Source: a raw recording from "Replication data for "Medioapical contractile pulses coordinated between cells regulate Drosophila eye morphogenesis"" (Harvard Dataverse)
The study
The authors image the apical surface of the retina in intact, living Drosophila pupae during lattice remodelling, and study actomyosin in the middle of the apical face of lattice cells (medioapical) as opposed to at their junctions. The collection holds wild-type, laser-ablated and Rho1-overexpressing eyes.

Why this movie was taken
It is one of several recordings in which a 740 nm two-photon laser was aimed at the medioapical network of one secondary lattice cell. The eye is inferred to be wild type apart from the reporters. Each ommatidium has four central cone cells and two primary pigment cells, framed by secondary (edge) and tertiary (corner) lattice cells and bristles. Grey is inferred to be Utr-GFP, reporting F-actin; only one of two recorded channels was deposited, so myosin II is not shown. The laser fired after the 5th frame, about 4 to 5 s by the acquisition settings (the paper gives 6 s). The target, inferred from the images, is about 60% from the left and 41% from the top. 180 frames, 1.0 s apart, 0 to about 180 s; 0.085 µm per pixel. Single optical plane, smoothed, fixed contrast; brightness can change with bleaching or focus. Straight black borders are in the source, probably from drift correction. Exact age is not in the file.

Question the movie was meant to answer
What happens to the targeted cell's apical face, its F-actin and the neighbouring cells after medioapical ablation, if anything, and when?

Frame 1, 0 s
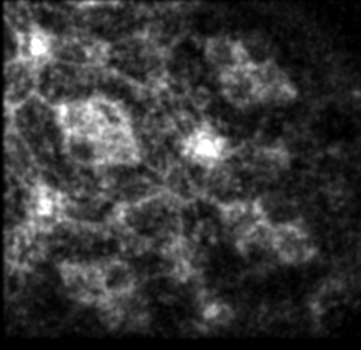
This is the pupal retinal epithelium seen from its apical face. Each ommatidium has four cone cells ringed by two primary pigment cells, and neighbouring ommatidia share a lattice of narrow secondary and tertiary cells with bristles at alternate corners. Adherens junctions connect the cells. Other work shows that lattice cells pulse: contractile actomyosin across the middle of the apex can draw the face inward, while junctional actin assembly helps edges lengthen again. Ablating one cell's medioapical network asks whether it carries tension: if so, the face should widen and pull on its neighbours, and actin repair might then recover it.

The tissue is still unablated, so this is the mechanical baseline. Utr-GFP shows F-actin densest in the cone-cell clusters, as a mesh with sparser pockets. Fainter, patchy F-actin covers the primary and lattice cells, with thin filamentous lines probably marking junctions. The intense foci at alternate corners around the best-resolved ommatidium are probably bristle groups. One lies right beside the inferred target, so its signal should not be mistaken for the target's own network. The target's outline is hard to trace, and a single frame cannot show whether its face is contracting or relaxing. Weaker signal toward one side probably means that part of the curved eye lies off the focal plane.

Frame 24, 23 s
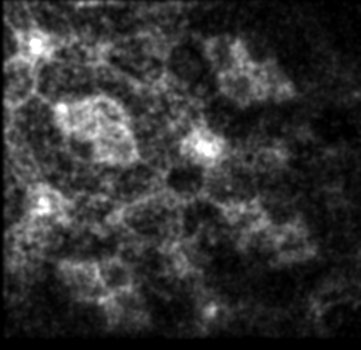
One lattice cell beside the central bristle group loses much of its apical F-actin almost at once, and the gap then spreads. The patchy Utr-GFP mesh is steady through 4 s; in the next frame, the first after the shot, local signal has dropped by about 40%, and a gap of roughly 2 µm² is open by 6 to 8 s. By 23 s it has grown to about 3 µm², rounded and darker, with F-actin lines along part of its edge. It lies between two ommatidia, as a secondary cell would, so this is probably the target; the supplied coordinate falls on the bristle group, a few micrometres away.

The immediate step could be destroyed mesh, bleached reporter or both. Bleaching alone should then refill, whereas the gap deepens and widens for another 15 s or so. That fits better with a severed network under tension, its remnants recoiling or disassembling while the face relaxes. A bulge lifting cortex out of the focal plane remains possible.

The cell's outline is only partly resolved, so I cannot separate a widening face from actin clearing inside it. The cone-cell clusters and bristle group show no clear displacement, so any response looks local, and the clearing has not begun to refill.

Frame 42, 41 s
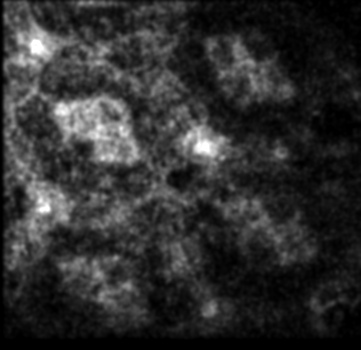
The F-actin-poor clearing in the probable target cell has stopped growing but is not closing. Its area holds at about 3 µm² from 23 to 41 s, with swings of roughly 10%, and its centre stays dark or darkens slightly. A little faint Utr-GFP mesh advances from the flank away from the central ommatidium while the other edges hold or retreat, so the gap looks more compact without becoming clearly smaller. The fast phase of recoil or disassembly has probably run its course, leaving surviving mesh and cell borders in rough mechanical balance around the gap. If new cortical actin is assembling from the margin, it has not outpaced loss.

Cone-cell clusters and bristle groups keep their positions, so neighbours still show no lasting pull. The long junctional line below the gap persists to 38 s, then blurs at 41 s as lines elsewhere also soften, which suggests focal drift rather than junction loss. That drift also makes small changes in the gap's edge uncertain.

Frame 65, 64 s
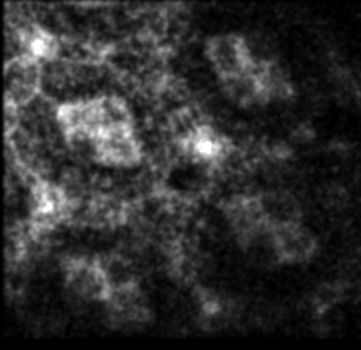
The probable target cell has not rebuilt the missing F-actin; instead its clearing resumes growing, slowly, from about 3 µm² at 41 s to just under 4 µm² by 64 s, with the centre still dark. Repair from the margin would shrink it. Probably the local cortex has lost much of its actin or cannot yet nucleate new filaments, while pull from the surrounding mesh or neighbouring cells keeps opening the gap. Continued disassembly at its edge would look the same. Most other lattice and primary-cell areas do not darken in step, so a general change of focus does not easily explain this growth.

The junctional line below the clearing is still traceable at 45 to 49 s, then breaks into patches, while cell outlines at the far-left edge of the central ommatidium sharpen by 64 s. Opposite changes across the field suggest the tilted epithelium is shifting through focus, so neither shows junction remodelling. Cone-cell clusters and bristle groups essentially hold position, so the neighbours still show no resolvable recoil or collapse.

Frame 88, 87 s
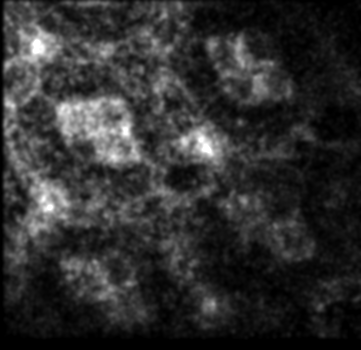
The probable target cell still has not rebuilt its apical F-actin more than 80 s after the shot. Its clearing stays dark and continues to widen gradually, from just under 4 µm² at 64 s to about 4.5 µm² at 87 s, when it also looks more angular. Bleached Utr-GFP should exchange back from the cytoplasm over this time, so lasting darkness favours real loss of filaments, or cortex displaced from the focal plane, over bleaching alone. Slow spreading after the first fast opening would suit a face yielding gradually once its central network is cut, or mesh still being lost at the gap's edge.

By 87 s, F-actin strands trace the clearing's left and lower sides more continuously. If these are junctions, the medioapical mesh is missing while the cell's border survives, and the gap may fill much of a relaxed apical face. Remnant mesh gathered at the rim would look similar. Fine lines also sharpen elsewhere in the lattice, so a focal shift toward the junctions probably contributes.

The neighbouring cone-cell cluster keeps its outline while its internal actin mesh flickers, and the bristle groups hold position, so no spreading mechanical response is resolved.

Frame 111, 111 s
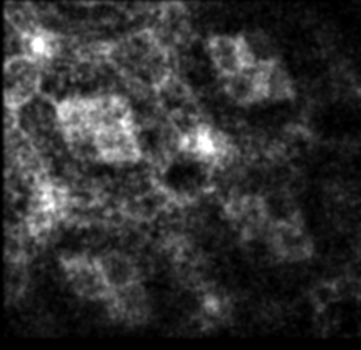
The probable target cell remains without apical F-actin, now more than 100 s after the shot, and its clearing keeps enlarging slowly, from about 4.5 µm² at 87 s to about 5 µm² at 111 s. Brief narrowings and widenings ride on this trend, but none starts a contraction or repair. By 111 s the clearing is rounder and evenly dark, with a curved Utr-GFP band along its lower-left side that has brightened since 87 s. Rounding probably reflects pull shared more evenly around the margin, by junctional actin or by mesh gathered there. A contractile ring closing the gap would have made it shrink, and it has grown. A bulging or sunken apex could also look like this.

The neighbouring cone cells keep their outer outline while the F-actin inside redistributes: a bright edge facing the lattice fades after 96 s, and a dark pocket at the opposite corner partly fills by 111 s. This is probably ordinary cortical turnover, since nothing ties it to the ablation. Junctions far from the target also sharpen, so focus contributes. Bristle groups hold position, giving no sign of delayed pull on neighbours.

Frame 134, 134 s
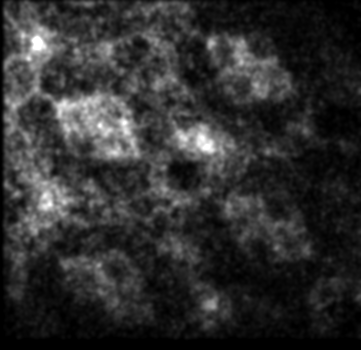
The probable target cell still lacks apical F-actin about 130 s after the shot, and its clearing has paused in its spread. The area stays near 5 µm², perhaps a little smaller at 134 s, and the centre stays dark, so repair is not established. Forces pulling the gap open and resisting it are probably close to balance again, as they seemed to be between 23 and 41 s.

The curved Utr-GFP band along the clearing's lower-left side is most continuous at 111 to 119 s, then becomes patchier by 123 to 134 s while losing little of its overall brightness below the gap. It lies close to the junctional line seen there before the shot, so it is probably at least partly a surviving cell border drifting through focus. Cortical mesh gathered along that border may add to it. The clearing is squarer at 134 s, so evenly shared pull around its margin is not a lasting state.

The neighbouring cone cells keep their outline while their mesh flickers, and the bristle groups hold position, so the lasting response remains confined to the target.

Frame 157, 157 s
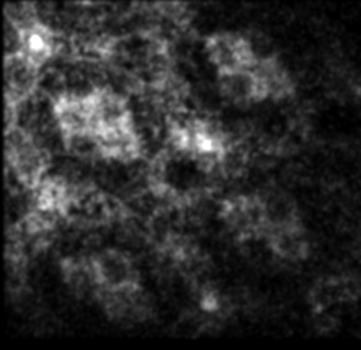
The probable target cell still has no restored apical F-actin about 150 s after the shot, and its clearing begins to enlarge again. It is steady at about 5 µm² to 147 s, then reaches about 5.5 µm² by 153 to 157 s. The curved Utr-GFP band on its lower-left side is again traceable at 138 s and stays recognisable through 153 s, before broadening into a diffuse patch at 157 s. A persistent border drifting through focus fits this well, with cortical actin repeatedly assembling there as an alternative. Either way, the marginal actin is not closing the gap.

The neighbouring cone cells keep their outline and an F-actin-poor pocket at one corner while their mesh flickers. The bristle group keeps the two foci that have been distinct since about 87 s, as junctional lines at the far left soften, probably a focal shift. That shift could also account for part of the clearing's renewed growth. Neighbours show no delayed pull.

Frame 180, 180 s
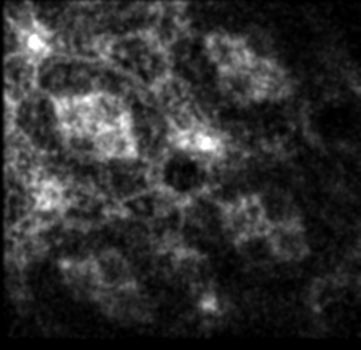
The probable target cell ends the recording without rebuilding its apical F-actin, about 175 s after the shot. Its clearing is largest here, about 6 µm², roughly twice its size at 23 s, and is round and sharply bounded at 180 s. Junction-like Utr-GFP lines run away from its lower margin, one toward the left below the central ommatidium and one between cells below. Lines with the same layout were visible before the shot, so these are probably old junctions returning to focus, not new ones. Their return supports a surviving cell border around a face stripped of mesh. The border below the clearing lies roughly 0.5 µm farther out than at the start, which would suit a relaxing face, but shifts of about 0.3 µm occur elsewhere in the field.

The outer borders of the central ommatidium's primary cells also sharpen from 169 to 180 s, probably because focus is nearer the junctions, not because junctional actin is assembling. Some other lattice faces darken over the same seconds, so part of the late enlargement is probably focus too. None becomes as uniformly dark as the target, though a locally displaced apex remains possible.

Cone-cell clusters and bristle groups hold position. The movie therefore shows rapid, lasting, local F-actin loss that spreads, while relaxation of the face and pull on immediate lattice neighbours remain unproven.

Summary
Lattice cells in the pupal retina carry an actin network across the middle of the apical face and a junctional belt around its edge. In other work, pulses of medial-apical actomyosin and cycles of junctional contraction and growth shape these cells [PMC12848579]. Here Utr-GFP shows an intact, patchy mesh until the shot. The probable target, a secondary cell beside the central bristle group, loses about 40% of its local signal in the first frame after it. A gap of roughly 2 µm² at 6 to 8 s widens to about 3 µm² by 23 s, holds that size to 41 s, spreads slowly to about 5 µm² by 111 s, pauses, and ends near 6 µm², round and dark. It never closes. The F-actin line below it lies close to a junction seen before the shot, so it is probably mainly a surviving border that drifts in and out of focus. Neighbouring cone cells and bristle groups keep their places apart from about 0.4 µm of slow drift shared across the field. The response is probably local loss of the medioapical network, with slow spreading and no repair within three minutes.

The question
The movie answers this partly. Medioapical F-actin is clearly lost: the mesh is present at 0 to 4 s, broken at 5 s, broadly cleared at 23 s and still absent at 180 s. The immediate step alone could include bleaching, but growth over the next 15 s and the lack of refilling argue against bleaching as the whole cause. Five other ablations in this dataset behave alike at first, with a gap opening within a few seconds and enlarging over the following tens of seconds. Whether the apical face expands is unresolved, because its outline is only partly traceable before the shot. The doubled clearing, and a lower border about 0.5 µm farther out by the end, are compatible with a relaxed, widened face. They are also compatible with mesh lost at the edge, a bulging or sunken apex, or late focal drift. Cone cells and bristles show no clear recoil or collapse, although immediate lattice neighbours could not be outlined. No recovery appears.

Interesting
First, the clearing grows in stages: a step within a second or so, a fast phase to 23 s, a plateau, slow growth from about 41 to 111 s, a pause, and a last enlargement after 147 s. The fast phase may be recoil of cut mesh and the slow one gradual yielding of the face. I am fairly sure of the growth to 111 s, which most control areas do not share, and less sure of the last stage, when some other lattice faces also darken. Stacks with membrane and myosin markers in several ablated cells would test it.

Second, the adjacent bristle group is rounded at 0 s, already flatter by about 41 s, and has two distinct foci from about 87 s as the clearing nears its edge. A relaxing target could press on it or stop pulling on it. Confidence is low, since the second focus is present from the start and focus may simply resolve it; compare its shape with unablated bristle groups in three dimensions.

Third, F-actin inside the cone cells rearranges while the cluster's outline stays stable, and one corner pocket, clear at 0 and 41 s, partly fills later. Cone cells may turn over their apical cortex without changing shape. I am fairly sure of the redistribution, unsure of its cause; longer unablated recordings with myosin, and Utr-GFP photobleaching, would separate contractile pulses from turnover.

